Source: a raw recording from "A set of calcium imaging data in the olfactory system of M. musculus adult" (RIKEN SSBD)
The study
In vivo two-photon GCaMP imaging of the adult mouse olfactory system, from sensory neurons to mitral/tufted cells, comparing activity during nasal airflow and during odors at several dilutions.

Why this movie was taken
It is one trial of a concentration series (blank, and 'Hex' at 1:2700, 1:900, 1:300 and 1:100), here 1:2700, the weakest. 'Hex' is hexanoic acid or hexanal; name and dilution are inferred from the file label. The mouse is tracheotomized, with artificial sniffing, one cycle per 0.6 s (inferred). GCaMP3 is in olfactory bulb mitral/tufted cells, probably dendrites in glomeruli (inferred). Both panels show the same 509 x 24 µm strip. Top: fluorescence, gray, lightly smoothed. Bottom: dF/F against the mean of 48-53 s, blurred 4 µm: black no change, red +30%, yellow +80%, white +150% or more, blue -25%, cyan -50%. 207 frames, 0.106 s apart, each the mean of 3 scans, cover 48.0 to 69.8 s of a 73 s recording. Stimulus times are not recorded; odor onset near 55 s is estimated from sampled trials of the series. Offset is not subtracted, and motion and bleaching are uncorrected.

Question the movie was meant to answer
Does fluorescence in the strip change around the estimated odor time at this dilution, and if so where, when and in which direction?

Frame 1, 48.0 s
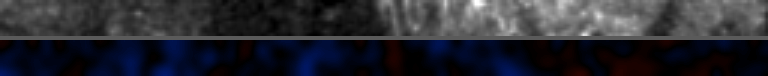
Mitral and tufted cells are the output neurons of the olfactory bulb. Each typically sends its main dendrite into one glomerulus, where axons of sensory neurons carrying the same odorant receptor release glutamate onto the dendritic tuft, while periglomerular and short-axon cells inhibit the tuft and the incoming terminals. Excitation lets calcium into the dendrites, and GCaMP3 reports it by brightening. Dimming can mean that inhibition has cut ongoing firing. Sensory neurons also respond to airflow pressure in other work, so artificial sniffing alone may drive this circuit every 0.6 s, faster than GCaMP3 can fully decay. The trial asks whether the weakest odor adds to or subtracts from that drive.

The strip probably crosses more than one glomerulus: a brightly labelled neuropil with streaks at its edge, perhaps dendrites entering, is separated by a dark gap, possibly a vessel or sparsely labelled tissue, from dimmer neuropil. Resting brightness reflects GCaMP3 amount as well as calcium, so the bright region need not be more active.

The dendrites are now near baseline, well before the estimated odor. Faint, patchy decreases in the dim neuropil and gap and slight increases in parts of the bright neuropil look like noise or sniff-phase variation; one frame cannot separate these.

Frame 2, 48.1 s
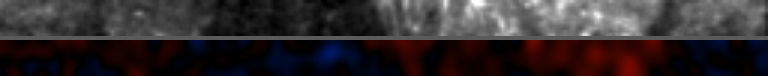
The dendrites in the bright neuropil may be taking up a little calcium together, about 7 s before the estimated odor, so any such rise would belong to ongoing or airflow-driven activity. In about 0.1 s, GCaMP3 fluorescence there goes from a patchy mix around baseline to a weak increase across most of the region, well below +30%. It is strongest in the part farthest from the dark gap and fades in the dimmer neuropil beyond, as might happen if tufts in one glomerulus share sensory input and their neighbours do not.

The dim neuropil on the other side of the gap goes from slightly below to about baseline or just above, so its earlier decrease was not sustained inhibition. The gap stays slightly low, where few photons make dF/F unreliable.

A small shift in focus or brain position could also brighten structured neuropil this way. Sniff-driven calcium should return every 0.6 s; one step cannot show that.

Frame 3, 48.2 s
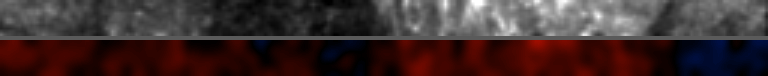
The dendrites now share a calcium rise across more than one glomerulus, as a common sniff-driven input would produce, but they do not all rise at once. GCaMP3 fluorescence in the part of the bright neuropil farthest from the gap had already risen at 48.1 s and gains little more, reaching about 9%. The streaked part nearer the gap and the dim neuropil across it make most of their rise in this step, to 6-8%. This weakens my earlier suggestion that the rise belonged to tufts of one glomerulus; glomeruli following the same airflow about 0.1 s apart would fit better. In other work mitral and tufted cells lock to sniffing without odor, at differing phases (PMC7378796).

The dim neuropil at the far end, beyond the bright region, goes the other way, to about 3% below baseline. Its tufts could be under inhibition from periglomerular or short-axon cells, or could follow the sniff at a later phase; neither is shown here. Small brain movement could also produce opposite changes in neighbouring regions.

The gap rises slightly with the dim neuropil, over most of its area, so this is probably not just photon noise. It may hold sparse labelled dendrites or collect out-of-focus light. A rise over about 0.2 s fits GCaMP3, but repetition every 0.6 s is still untested.

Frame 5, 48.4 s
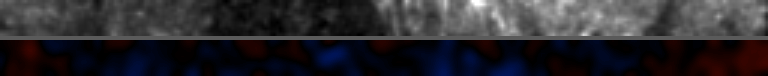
The tufts on both sides of the gap have lost their shared small rise, so no sustained excitation was building. GCaMP3 fluorescence in the bright and dim neuropil falls from about 6-9% at 48.2 s through roughly 4-6% at 48.3 s to patchy values near baseline at 48.4 s. The fall is therefore spread over about 0.2 s, as gradual as the rise. A brief sniff-driven calcium pulse, cleared before the next input, could end this way without any sudden movement.

The far-end neuropil reverses too, from about 3% low through near baseline to about 4% raised, so my suggestion of inhibition there now looks weak. Glomeruli following the airflow at different phases could alternate like this. Brain movement from heartbeat or tracheal breathing is the alternative, but the tissue shifts by less than 0.2 µm in plane, far too little to change a whole glomerulus by several percent. A small movement through focus cannot be excluded from one pulse. The gap falls with the dim neuropil, again following its neighbours.

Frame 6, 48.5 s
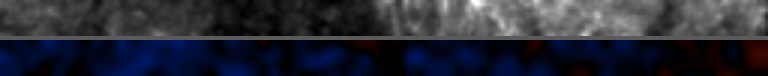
The tufts in the dim neuropil have probably reached the low point of a small, shared fluctuation, about 6.5 s before the estimated odor. Their GCaMP3 signal falls from patchy values near baseline to a weak decrease across most of the region, smaller than -25%. The bright neuropil dips mainly on the side near the gap, while the far end stays slightly raised over a smaller area.

The dim neuropil has now gone from slightly low to raised and back to low in about 0.5 s, close to one sniff cycle. Calcium entering on each sniff and then being cleared could do this, and the low point would be the trough between inputs rather than inhibition. One cycle cannot establish that rhythm. Within the dim neuropil, one small bright structure persists while fine texture beside it fades, so a slight focus shift or photon noise may contribute.

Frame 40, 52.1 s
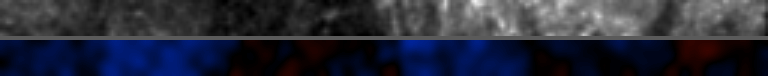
The tufts are still fluctuating around the same baseline about 3 s before the estimated odor, with no sustained excitation or inhibition. The pulse has now recurred about every 0.60 s since 48.5 s, so it follows the sniff rate rather than noise. GCaMP3 fluorescence in the dim neuropil and the near-gap part of the bright neuropil goes from low to near or above baseline and back to low within about 0.5 s; the present decrease is a trough of that cycle. The granular part farther from the gap peaks about 0.1 s earlier, and the far end is nearly opposite, falling while the dim neuropil rises. Each region keeps one phase throughout and phase changes at the borders between regions, as expected if each glomerulus follows airflow with its own delay. Sideways brain movement is too small to do this, though rhythmic motion through focus remains possible.

A thin process in the gap, only a faint spot at 48.0-48.5 s, brightens by about half between roughly 51 and 52 s and fades again within about 0.5 s, while the gap around it changes little. The gap is therefore at least partly labelled tissue, not simply a vessel. A brief calcium transient in a dendrite fits this time course better than a slow focus drift, but a short focus shift is not excluded.

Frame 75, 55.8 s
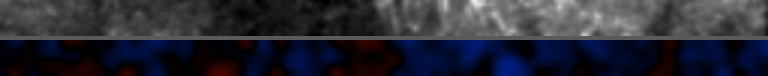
The tufts show early signs of suppression, not excitation, about 0.8 s after the estimated odor onset, though the delivery time is uncertain. The granular part of the bright neuropil, which pulsed to about 10% until 54.8 s, stays 2-7% below baseline from about 55.1 s with its sniff peaks nearly lost. The far end, which had swung by about 4% each way, goes from +7% to -4% without its usual rise in between. At this time the granular tufts are also lowered in the three stronger-odor trials, but not in the blank, where they are slightly raised. Inhibition of ongoing mitral/tufted firing, perhaps through periglomerular or short-axon cells, fits this better than a focus shift or bleaching.

The near-gap streaked part still follows the sniff: GCaMP3 fluorescence is weakly raised at 55.4-55.5 s and low by 55.7-55.8 s, much as before the odor, although its troughs are getting deeper. The half of the dim neuropil next to the gap does the same.

The half of the dim neuropil farthest from the gap, probably a separate glomerulus, began larger pulses at 53.6 s, reaching 12-15% by 54.9 s and falling back to 7% at 55.4 s. These start before the estimated odor, so they may be spontaneous, unless odor arrived earlier than estimated.

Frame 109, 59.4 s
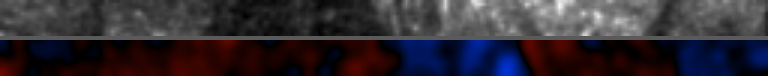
Tufts in two regions have now been held down for about 3 s, most likely by odor-evoked inhibition, about 4 s after the estimated onset. The streaked neuropil, bounded from the granular glomerulus by a sharp oblique border, stays below baseline from about 56.2 s. It averages about -8%, reaches about -20% in places, and its sniff swing has halved. The far end stays about 6% low and its swing falls by more than half. Both keep their full swing in the blank, and at the three stronger dilutions the far end is lowered further, by about 10%. Brain movement could not easily stop in these regions while the dim neuropil still pulses at full size. This favours calcium as the source of the rhythm. In other work odors suppress some mitral/tufted glomeruli beside excited ones (PMC11908152); periglomerular or short-axon cells may act here.

The granular glomerulus recovered from its early decrease by about 57 s and is now raised by 3-9%. The blank reaches similar levels, so this is not evidence of excitation. What does change is its timing: its pulses, which had led the dim neuropil by about 0.1 s, now come almost together with them.

The dim half farthest from the gap pulsed to 12-18% on each sniff from 56.0 to 58.5 s, then subsided. Other trials do not show this, so it may be spontaneous.

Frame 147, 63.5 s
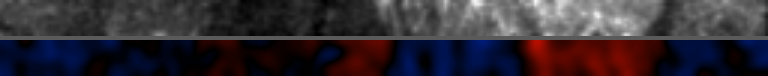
The tufts in the granular glomerulus have gone through a strong excitation and are already past its peak, about 8.5 s after the estimated odor onset. GCaMP3 fluorescence there rises steeply from about 61.2 s and peaks near 61.9 s at about +36% averaged over the glomerulus, close to +60% in its brightest patch. Later sniff pulses are smaller, 29% at 62.5 s and 20% at 63.1 s, with a dip to 8% at 63.3 s and a new upturn by 63.5 s. Calcium thus seems to enter on each sniff and to be only partly cleared between them.

Other tufts peak just before. The neuropil at the edge of the gap, beside the streaks, climbs from about 60 s to 29% at 61.4 s, and the dim half farthest from the gap reaches 18% at 61.6 s. The suppressed streaked part regains peaks above baseline from 61.9 s, and the far end starts to recover after about 62.6 s.

The granular peak comes at nearly the same time, 61.7-62.1 s, in all three stronger-odor trials, and no such peak occurs in the blank. A time that does not shift with dilution argues against slow build-up to threshold. It would fit an event at a fixed time, such as the odor ending: some mitral/tufted cells respond to falling odor concentration in other work (PMC6397952). Odor offset is not recorded, so this is a guess.

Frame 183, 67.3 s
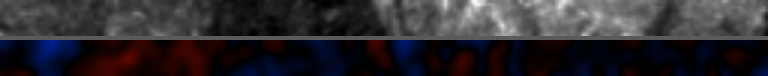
The tufts of the granular glomerulus have lost their sustained excitation, about 12 s after the estimated odor onset. Two further pulses, 20% at 63.6 s and 23% at 64.2-64.3 s, end the response; the next peaks are only about 5-8%. By 66.7 s GCaMP3 fluorescence is weakly raised, and by 66.9-67.2 s at or just below baseline. Falling sensory input would let calcium clear and leave only the rhythm seen before the odor; adaptation could also do this.

The contrast across the oblique border has gone too. The streaked neighbour overshoots, pulsing to 9-13% at 63.8-64.9 s, and then returns to its earlier swing around baseline. The far end regains its full swing from about 63.9 s, again out of step with the dim neuropil. The overshoot could be rebound after suppression, although the blank reaches similar single peaks. The return of both regions to baseline and full rhythm fits released inhibition and argues against focus drift or bleaching.

The dim neuropil now divides: the half near the gap swings as before, while the half farthest from it stays about 5% low. The blank shows the same slow decline in this half, so lingering odor inhibition is unlikely; slow baseline drift there is more probable.

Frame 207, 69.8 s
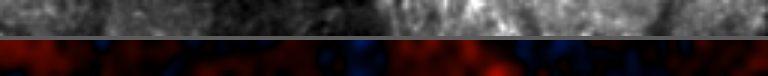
The tufts have settled back into the weak sniff-locked fluctuation seen before the odor, about 15 s after its estimated onset, with no sustained excitation or suppression. GCaMP3 fluorescence in the dim and streaked neuropil falls below baseline by 69.4-69.5 s and is raised by 69.7-69.8 s, while the far end does the opposite, high first and then near baseline. Rhythm size and phase in the regions are again close to those at the start, and the granular glomerulus again leads the dim neuropil by about 0.1 s. The dim half farthest from the gap has drifted back up and swings with the rest.

The granular glomerulus stays mostly at or below baseline, rising only slightly near 69.1 and 69.7 s, which confirms the end of its excitation. The streaked neighbour is higher at some moments because it is near its sniff peak; on average it is at baseline, so no rebound remains.

Overall, the trial fits suppression of the streaked neuropil and far end through most of the estimated odor period, then a late, reversible excitation of the granular glomerulus of about +36% at its peak. Both recur at the stronger dilutions, although the streaked suppression is weak at the strongest, and neither occurs in the blank. This supports an odor cause, with only one trial at each dilution.

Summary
Mitral and tufted cells collect sensory neuron input in glomerular tufts, and local interneurons can suppress neighbouring tufts. GCaMP3 reports the resulting calcium.

From 48.0 to about 55 s the tufts pulsed weakly, by about 4-6% each way, every 0.60 s, the sniff period. Each region kept its own phase: the granular glomerulus (a probable identification) led the dim neuropil by about 0.1 s, and the far end was nearly opposite. From about 55-56 s several tufts were held down. The granular glomerulus was low until about 57 s. The streaked neuropil averaged about -8% until about 61.7 s and the far end about -6% until about 63 s, both with their sniff rhythm at least halved. The neuropil at the gap edge then peaked at 61.4 s (+29%), and the granular glomerulus at 61.9 s: about +36% on average, near +60% in its brightest patch. Its pulses shrank until 64.3 s, and by 67 s all regions were back near the earlier rhythm.

The whole time course corrects two early readings. The rhythm is probably mostly calcium, because it weakens in suppressed glomeruli while their neighbours keep pulsing, and sideways movement is below 0.3 µm. The granular glomerulus's weak rise at 57-60 s is not clearly larger than in the blank.

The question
Yes. Fluorescence changes around the estimated odor time, and the first change is a decrease. The granular glomerulus and far end drop from about 55-56 s, and the streaked neuropil from about 56.2 s. The largest change is a late increase in the granular glomerulus from about 61.2 to 64.3 s, with a briefer one at the gap edge just before it. The blank shows neither the sustained decreases nor the late peak. The trials at 1:900, 1:300 and 1:100 show both, with a deeper far-end decrease (about -10%) and granular peaks of +33 to +41%; the streaked decrease is weak at 1:100. An odor cause is therefore likely even at 1:2700. Stimulus times are not recorded and there is one trial per dilution, so latency and dose dependence remain approximate. Motion through focus was not measured directly. The pulses in the dim half farthest from the gap start at 53.6 s, before the estimated onset, and are not assigned to the odor.

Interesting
1. The granular peak falls at 61.7-62.1 s at all four dilutions. Input building slowly to threshold should shift earlier with more odor, so this looks more like a response to a timed event, perhaps odor offset; some mitral/tufted cells respond to falling concentration in other work (PMC6397952). I have moderate confidence in the fixed timing and low confidence in the cause. Varying the odor duration would test it: an offset response should move with the end of the odor.

2. During the odor the granular glomerulus's pulses shift later, from leading the dim neuropil by about 0.1 s to nearly in step. The shift appears in all four odor trials, then reverses, and is absent in the blank. Odor may change when tufts fire within a sniff even when the mean signal changes little. I am moderately confident. Recording the airflow trace and repeating trials would give absolute phases.

3. The far end loses most of its sniff rhythm while it is suppressed. Lateral inhibition of the tufts, or reduced sensory input to that glomerulus, could each do this, and the movie cannot separate them. Imaging sensory terminals and tufts in the same glomerulus, or locally blocking GABA receptors, would: lateral inhibition of tufts should leave the terminals pulsing.

